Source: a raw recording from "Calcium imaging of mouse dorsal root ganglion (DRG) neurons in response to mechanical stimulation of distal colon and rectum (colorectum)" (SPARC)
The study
The authors remove the colorectum with its spinal nerves and T12 to S1 ganglia, keep them in warm Krebs solution, stimulate the colorectum mechanically and then chemically, and record which ganglion neurons respond and where they lie.

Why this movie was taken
It is one of many recordings, across ganglia, mice and stimuli, made to map colorectal sensory neurons; it was not chosen for what it shows. This is the L2 ganglion of a female, 18.5 weeks, zymosan group (not explained in the record). VGLUT2 sensory neurons express GCaMP6f, brighter when calcium rises. The file name suggests graded distension, probably 15 to 60 mmHg; onset times are not recorded. Only a small share of the neurons serve the colon. Top: widefield fluorescence, reduced in size. Bottom: the same field, aligned, showing each spot's rise over baseline relative to its surroundings (black none, white 4%), lightly smoothed; whole-field changes are hidden, and movement, focus shifts or debris can light it up. Rings or crescents are probably dust. 175 frames, one in 12 of 2100, span about 35 s (timed from other recordings), so brief events can be missed. Scale unknown.

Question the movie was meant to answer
Do any neurons in this ganglion change their calcium signal during the stimulus, and if so where and when?

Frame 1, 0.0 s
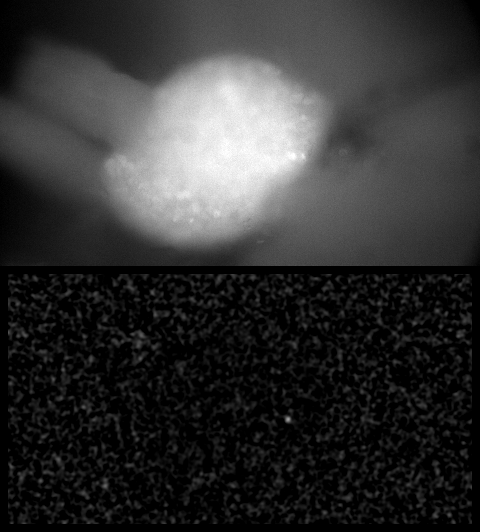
The L2 dorsal root ganglion holds the cell bodies of sensory neurons, each sending one axon branch to the periphery and another to the spinal cord. When the colorectal wall stretches, mechanosensitive endings depolarize and fire. Spikes travelling toward the cord can also invade the soma, where voltage-gated channels admit calcium and GCaMP6f brightens, typically rising quickly and decaying over a second or so. The soma is thus a readout of firing that begins centimetres away. Graded distension should test which neurons are recruited and at what pressure; since few L2 neurons serve the colon, most should stay silent, their endings lying in skin, muscle or other viscera.

At the start, the ganglion is largely at rest. Individual somata are resolved along its margins, while overlapping cells and out-of-focus light blur the centre; the dimmer cords leaving one end are probably nerve or root. Resting brightness reflects indicator amount as well as calcium, so bright cells need not be active. One soma-sized spot, about 3% above its baseline, stands out at the margin beside the root-free end. It lies just inward of a pair of bright cells, beside the nearer one rather than on it, so it is probably a separate, dimmer neuron that is already firing. Neither bright cell is raised with it, which makes movement a poor explanation.

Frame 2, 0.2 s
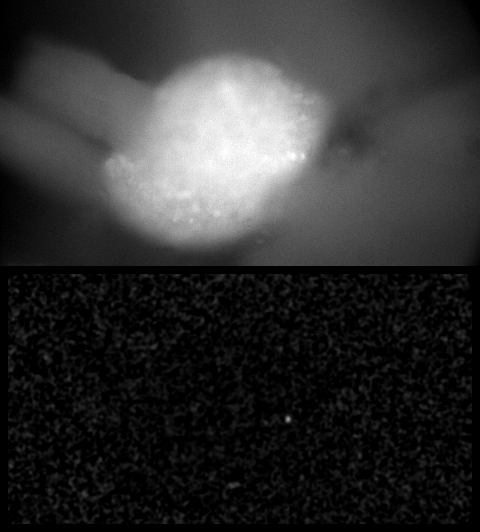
The ganglion stays quiet, with no new neuron recruited. The one candidate, just inward of the two bright somata at the margin away from the roots, is still about 3% above its baseline, while the surrounding noise has changed pattern and faded. That persistence makes random noise unlikely. It fits GCaMP6f, whose signal outlasts each spike by hundreds of milliseconds, so one earlier burst or continuing low-rate firing could hold the soma up for 0.2 s. The adjacent bright soma, which would show any displacement more strongly, does not change, so calcium is the better reading.

A faint streak near the opposite, lower margin lies close to small specks that shift between frames, so it is probably drifting debris rather than a neuron. Nothing yet suggests that colorectal afferents are being driven by stretch.

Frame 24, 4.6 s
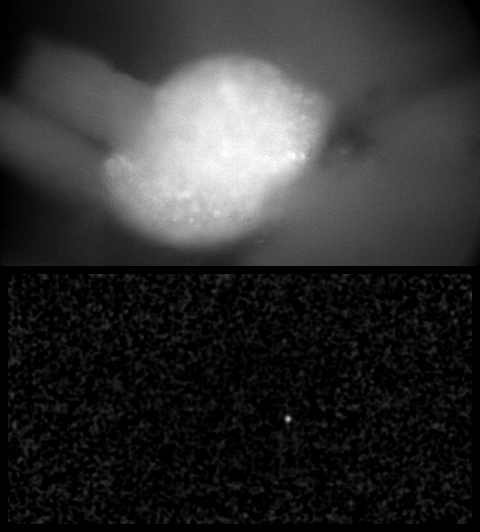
The one candidate neuron, just inward of the bright pair at the margin away from the roots, falls back to baseline and then climbs again, while the rest of the ganglion stays silent. Its calcium drops from about 3% above baseline to under 1% by 1.0 s and reaches baseline at 1.8 s, as GCaMP6f should after firing stops. It then rises in steps: small bumps at about 2.4, 3.0 and 3.8 s, each higher than the last and partly cleared before the next, lead to about 4% at 4.6 s.

A sawtooth like this is what a soma should show when single spikes or short bursts arrive less than a second apart and each adds calcium before pumps and exchangers have removed the last. Slow movement or refocusing would give a smooth change shared with the neighbours, and the adjacent bright somata do not follow it.

The restart could be ongoing activity or the foot of a response; without a known distension onset, it cannot be tied to stretch.

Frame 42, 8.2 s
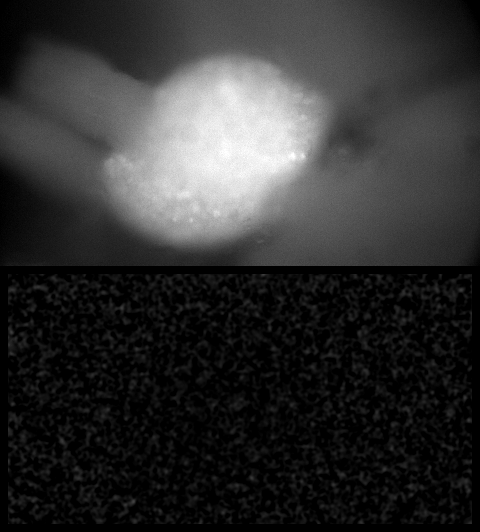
The candidate neuron reaches its strongest signal yet and then returns to baseline, completing a second episode. Its calcium holds a plateau of about 6% from 5.0 to 6.2 s, is clearly lower at 6.4 s, is still near 2.5% at 7.0 s and reaches baseline at about 8.0 s. A stepwise build-up of about three seconds followed by a fall of just under two fits a spike train that adds calcium until firing slows or stops, after which pumps and exchangers clear it.

The signal belongs to a third soma, compact and separate from the adjacent bright pair, whose own brightness stays within half a percent or so throughout. That makes this a calcium event in one cell, not movement or a change of focus.

Two episodes separated by a short gap suggest intermittent, perhaps spontaneous firing. Stretch could also drive it, but no second neuron is clearly recruited and the distension onset is unknown. A faint patch deeper in the blurred mass at about 5.6 s is barely above noise and could be a weak event in another cell.

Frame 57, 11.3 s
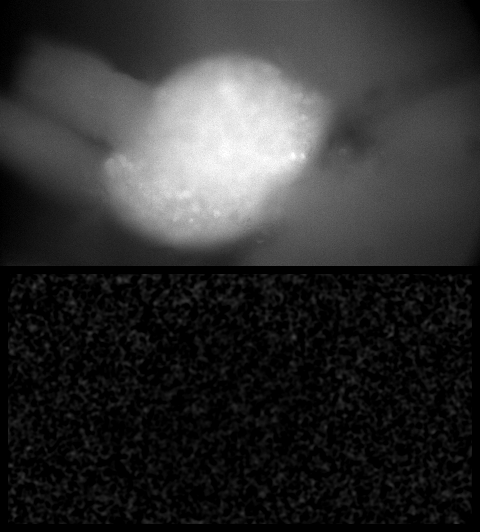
A second neuron has fired. It lies deeper in the ganglion, in the blurred mass between the bright pair and the somata clustered along the lower margin. It is at baseline at 8.2 s, peaks about 2.5% above it at 8.9 s, is much weaker at 9.3 s, just detectable at 9.7 s and lost in the noise by 10.3 s. A rise within 0.7 s and a fall over about a second is what GCaMP6f should show when a brief burst, or even a single spike, invades the soma and pumps and exchangers then clear the calcium.

The event is compact and fixed in place, and nothing else in the ganglion changes with it, so it is a convincing calcium transient. The first candidate stays silent here. Out-of-focus light from overlapping cells probably dilutes the transient's size.

One brief transient need not mean stretch: a rapidly adapting afferent could fire so at a pressure step, but so could a spontaneously active cell. By 11.3 s the ganglion is quiet again.

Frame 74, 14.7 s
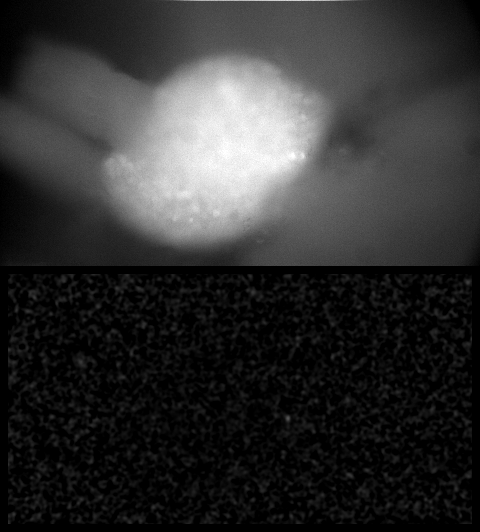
The ganglion stays quiet for most of this interval: from 11.3 to 14.3 s no soma rises above the noise, and the deeper neuron that fired near 8.9 s does not fire again. Its calcium has evidently been cleared, and whatever triggered that burst did not produce sustained firing. A slowly adapting stretch afferent would be expected to keep firing if pressure were held, so this silence gives no sign of one being driven here.

At 14.5 s the first candidate neuron begins to rise again, from its baseline to about 1% and then 2% at 14.7 s. It is probably the start of a third episode in an intermittently active neuron, after about six and a half seconds of silence. The apparent smear on the inner bright soma is this same third cell beginning to fill with calcium, since the bright soma itself does not change.

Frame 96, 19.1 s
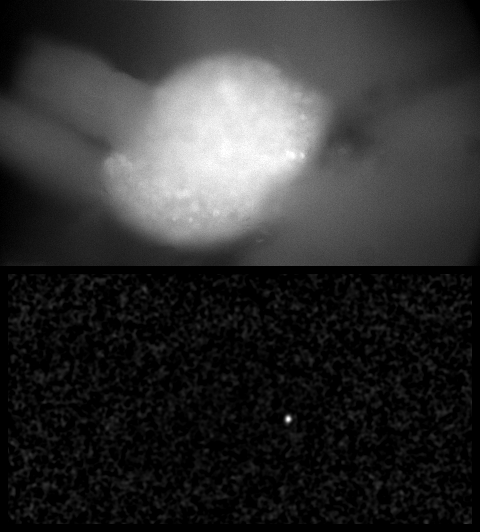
The first candidate neuron enters a third episode, while the deeper neuron and all other somata stay silent. It begins as three separate calcium transients, peaking at about 14.9, 15.7 and 16.5 s. Each rises within about half a second and is partly cleared before the next, and the third is the largest. At 17.1 s calcium is back to about 1.5%. It then climbs without a break to about 6% by 18.1 s and holds there to 19.1 s.

Evenly spaced transients giving way to a fused plateau fit single spikes or short bursts, a little over one per second, followed by much faster firing. In ganglia of this kind GCaMP6f follows single spikes up to about 4 per second, while at 8 per second they merge into a raised level (PMC6513768). The sampling here would also blur fast trains.

The inner bright soma seems to grow an inward shoulder because a third cell pressed against it is filling; neither bright soma changes. Recurrence after several seconds of silence suggests intermittent firing. It could be spontaneous or a response to stretch; without the pressure trace, neither can be chosen.

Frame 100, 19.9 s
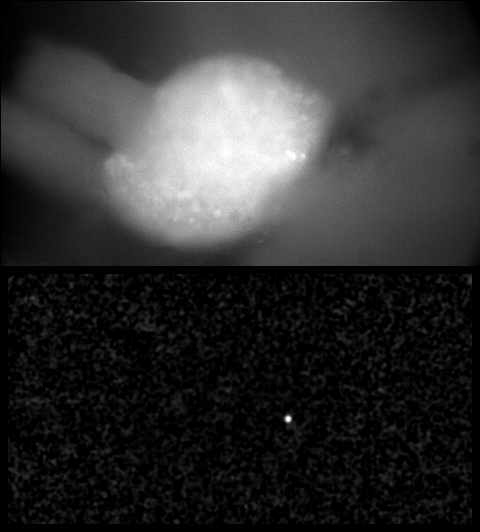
The first candidate neuron holds its calcium high, so its third episode is now a plateau of at least 1.6 s, while no second soma joins it. Its signal rises slightly between 19.1 and 19.9 s, to about 7% above baseline, without any decay. GCaMP6f left alone after a single burst should have begun to fade, so continued spiking is probably replacing calcium as fast as pumps and exchangers remove it.

The whole ganglion shifts very slightly at about 19.3 s, but the candidate had reached its plateau a second earlier and does not jump with the shift. The bright somata beside it do not change either, so neither sideways movement nor a change of focus explains the signal. The shift could be a tug from the distending colorectum, but bath flow or drift would do the same, so it does not date the stimulus.

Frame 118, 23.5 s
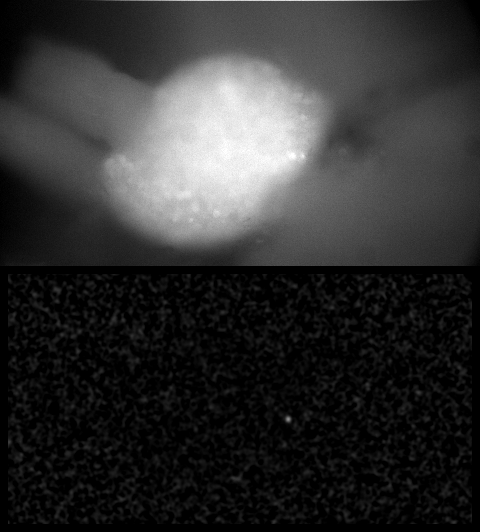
The first candidate neuron ends its long plateau and begins to clear its calcium, while the deeper neuron probably fires again, weakly. The candidate stays at about 6 to 7% until 21.1 s, sags to about 5% at 21.5 s and recovers to 7% at 22.3 s, as if firing paused for a fraction of a second. It then falls to about 4.4% by 22.9 s and 3.6% by 23.5 s, half its peak. Sustained spiking has probably slowed, letting pumps and exchangers outpace calcium entry. The inward shoulder on the bright pair shrinks with the signal, as the third soma empties of calcium.

In the blurred mass where the deeper neuron fired near 8.9 s, a faint patch appears at about 20.3 s, peaks at 20.7 to 20.9 s at roughly half the earlier size, weakens by 21.1 s and is gone by 21.7 s. Its recurrence there with a similar fast decay favours a second, smaller burst over noise. The candidate's plateau does not change with it, so the two seem to fire independently; nothing yet points to a shared stretch stimulus.

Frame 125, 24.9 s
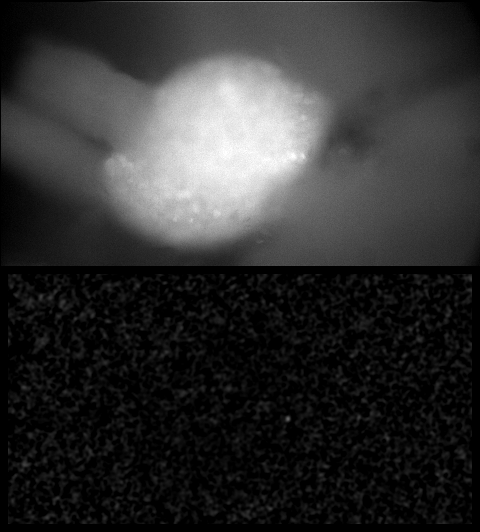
The first candidate neuron keeps winding down, but unevenly, while the deeper neuron and all other somata stay silent. Its calcium holds near 3.7% from 23.5 to 24.1 s, jumps to about 5% at 24.3 s, and then drops to about 2.6% at 24.7 s and 24.9 s.

Unaided clearance should be steepest early and then slow, with no rise on the way. The shelf followed by a small new transient therefore shows that firing thinned out rather than stopped: a few late spikes balanced the pumps and exchangers, and one more spike or short burst added calcium at 24.3 s. The descent from the plateau has now lasted over two seconds, longer than the fall after the second episode, as expected if some firing continued.

The whole ganglion shifts slightly at 24.9 s, but the drop was complete by 24.7 s. No other soma responds with the shift, so there is still no sign of stretch-driven recruitment.

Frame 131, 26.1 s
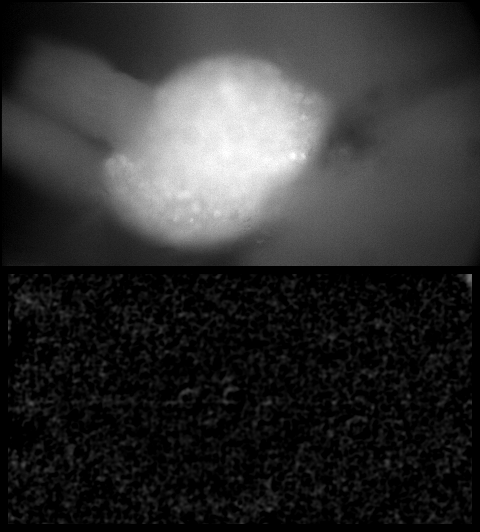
The first candidate neuron finishes its third episode, and no other soma becomes active. Its calcium is about 2% above baseline at 25.1 s and drains steadily, reaching the noise at about 25.9 s. With firing apparently stopped or very sparse, pumps and exchangers have returned it to near baseline. The bright pair now shows two compact somata without the inward shoulder, because the third cell has dimmed.

The ganglion makes a small shift at about 25 s and stays displaced, but the decay runs smoothly through it. The faint crescents that appear together over the ganglion are probably dust exposed by this shift, not recruited neurons. A lasting displacement could reflect a pull from the distending colorectum, but preparation drift fits too. If it was a pull, no sensory neuron visibly responds within the following second.

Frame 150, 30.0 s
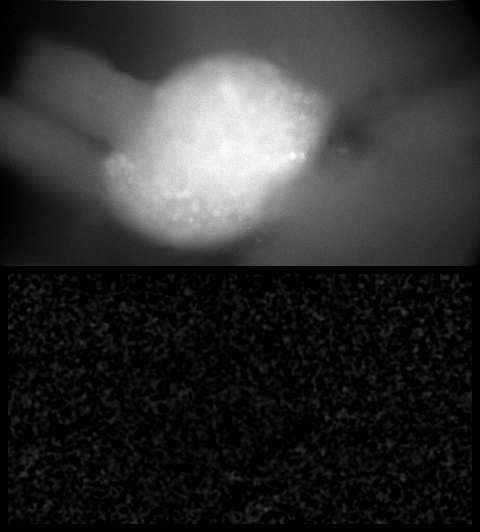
The ganglion is quiet throughout this interval: both previously active sites stay at or near baseline, and no new soma is recruited. The first candidate neuron has now been silent for about four seconds, still shorter than the roughly six-and-a-half-second gap before its third episode, so this silence fits intermittent firing and need not mean that a stimulus has ended.

The ganglion holds its displaced position until 29.8 s and steps most of the way back by 30.0 s, when the faint crescents vanish together, as dust shadows would. The displacement was therefore largely temporary. A distension pull and release could do this, but so could drift or bath flow. Neither the displacement nor the return produces anything like the candidate's earlier episodes, which were some ten times larger than any change at its site here. The bright pair stays a pair, with no third soma lit beside it.

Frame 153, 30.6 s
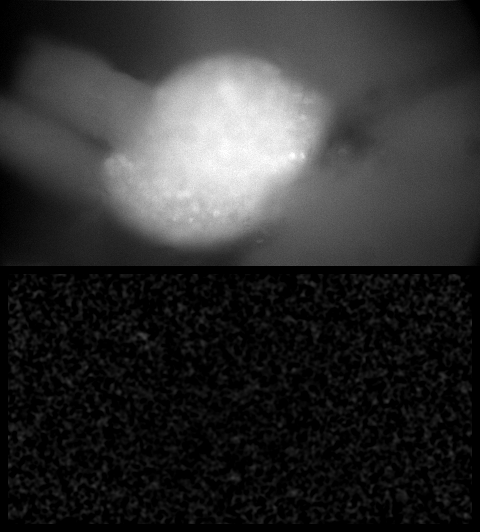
The ganglion stays quiet for these 0.6 s: neither the first candidate neuron nor the deeper neuron rises above baseline, and no other soma is recruited. The candidate has now been silent for nearly five seconds, so its pumps and exchangers are keeping calcium low, and any firing is too sparse to detect here.

A very faint fleck at 30.6 s lies where the nerve or root cord joins the ganglion. It is barely above noise, appears in one frame and matches no resolved soma, so noise or slight movement of that edge is likelier than a neuron firing.

The two bright somata keep their brightness, and the third soma beside them stays dim although the ganglion has just moved back. Nothing here indicates a response to stretch, or its release.

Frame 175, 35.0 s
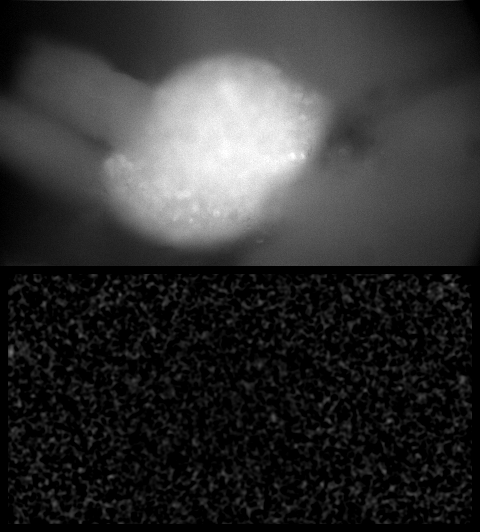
The ganglion ends the recording almost silent: the first candidate neuron shows no calcium rise, and no new soma is clearly recruited. At about 31.2 s a faint rise at the deeper neuron's site, about a third of its first transient, may be one more weak burst, but it is barely above noise. The candidate has now been silent for about nine seconds, longer than the roughly six-and-a-half-second gap before its third episode. Irregular spontaneous firing could pause this long, but so could a neuron whose drive has ended; without the pressure trace the two look the same. At 35.0 s the noise grows across the whole field, including outside the ganglion, so the faint flecks then, one just inward of the bright pair, are not evidence of firing.

Overall, one neuron fired in repeated episodes built from brief transients, and a deeper one gave a convincing brief transient and probably a weaker second. Their independent timing and the silence of the rest show no coordinated stretch response. That fits L2's sparse colonic supply, although brief or deep, out-of-focus responses could have been missed.

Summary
Sensory somata in the L2 ganglion report firing: spikes invading a soma open calcium channels, GCaMP6f brightens, and pumps and exchangers then clear the calcium. Over 35 s nearly every resolvable soma stayed silent. One neuron, a third soma just inward of the bright pair on the margin away from the roots, was about 3% above baseline at 0 to 0.4 s and back at baseline by 1.8 s. It rose again in steps from about 2.2 s, held about 6% from 5.0 to 6.2 s and was at baseline by 8.0 s. Its third episode opened with three transients peaking at 14.9, 15.7 and 16.5 s, fused into a plateau of 5 to 7% from about 18 to 22.5 s, and faded unevenly, with one more small transient at 24.3 s, by 25.9 s. A deeper neuron peaked at 8.9 s at about 2.5% and decayed by 10.3 s, with a probable weaker event near 20.8 s and two barely detectable ones near 5.6 and 31.2 s. The ganglion's small displacement from about 25 to 29.8 s recruited no neuron.

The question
Partly answered. Calcium changed in two neurons: the marginal one at 0 to 1.4, 2.2 to 7.8 and 14.5 to 25.7 s, clearest at 5.0 to 6.2 and 18 to 22.5 s, and the deeper one at 8.4 to 9.7 s, with a weaker event at 20.3 to 21.1 s. The 19.9 s frame shows the marginal neuron active, while 8.2, 26.1 and 35.0 s show it at baseline. Movement or refocusing does not explain it: the two bright somata touching or near it did not change, and the largest shifts came outside its rises. Whether stretch caused any of this is not answered, because distension times are unknown and the two cells fired independently. Other recordings of this ganglion at the same focal level argue against a simple stretch afferent: the marginal neuron stayed silent in a second distension recording and fired, more weakly, during mucosal shear; the deeper site was strongly active during shear. Brief or deep responses could have been missed, so silence elsewhere does not prove unresponsiveness. Tracing places colorectal afferents mainly in T10 to L1 and L5 to S1 ganglia (PMC12401814), so a sparse L2 response is expected.

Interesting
1. The marginal neuron's third episode began with transients about 0.8 s apart that merged into a plateau of over four seconds. This looks like sparse spikes or short bursts accelerating into a fast train, since GCaMP6f in such ganglia follows single spikes to about 4 per second and fuses at 8 (PMC6513768). It could be spontaneous bursting, as imaging has shown in inflamed mice (PMC11017743), or a slowly adapting response. Confidence in a calcium change is high; in its cause, low. Recording the nerve during imaging, with the pressure trace and local anaesthetic between colon and ganglion, would separate these.

2. The bright soma touching the marginal neuron stayed flat, within about 1%, while its neighbour rose 7%. In mouse colitis, gap-junction coupling between satellite glia increases and a minority of neurons become coupled (PMC4602093); no such spread is visible here. Confidence is high that these neighbours did not follow, but low that coupling is absent, since one cell is little evidence. Stimulating single somata in zymosan and control ganglia, with and without gap-junction blockers, would test it.

3. The deeper neuron's transient, up within 0.7 s and cleared in about a second, resembles the single transients of the marginal neuron. The deeper site also held a raised signal for about four seconds in the shear recording. The two cells therefore probably differ here in firing pattern more than in calcium clearance; confidence is moderate, because out-of-focus light blurs the deeper cell. Retrograde colonic labelling and receptive-field probing would show whether either serves the colon.

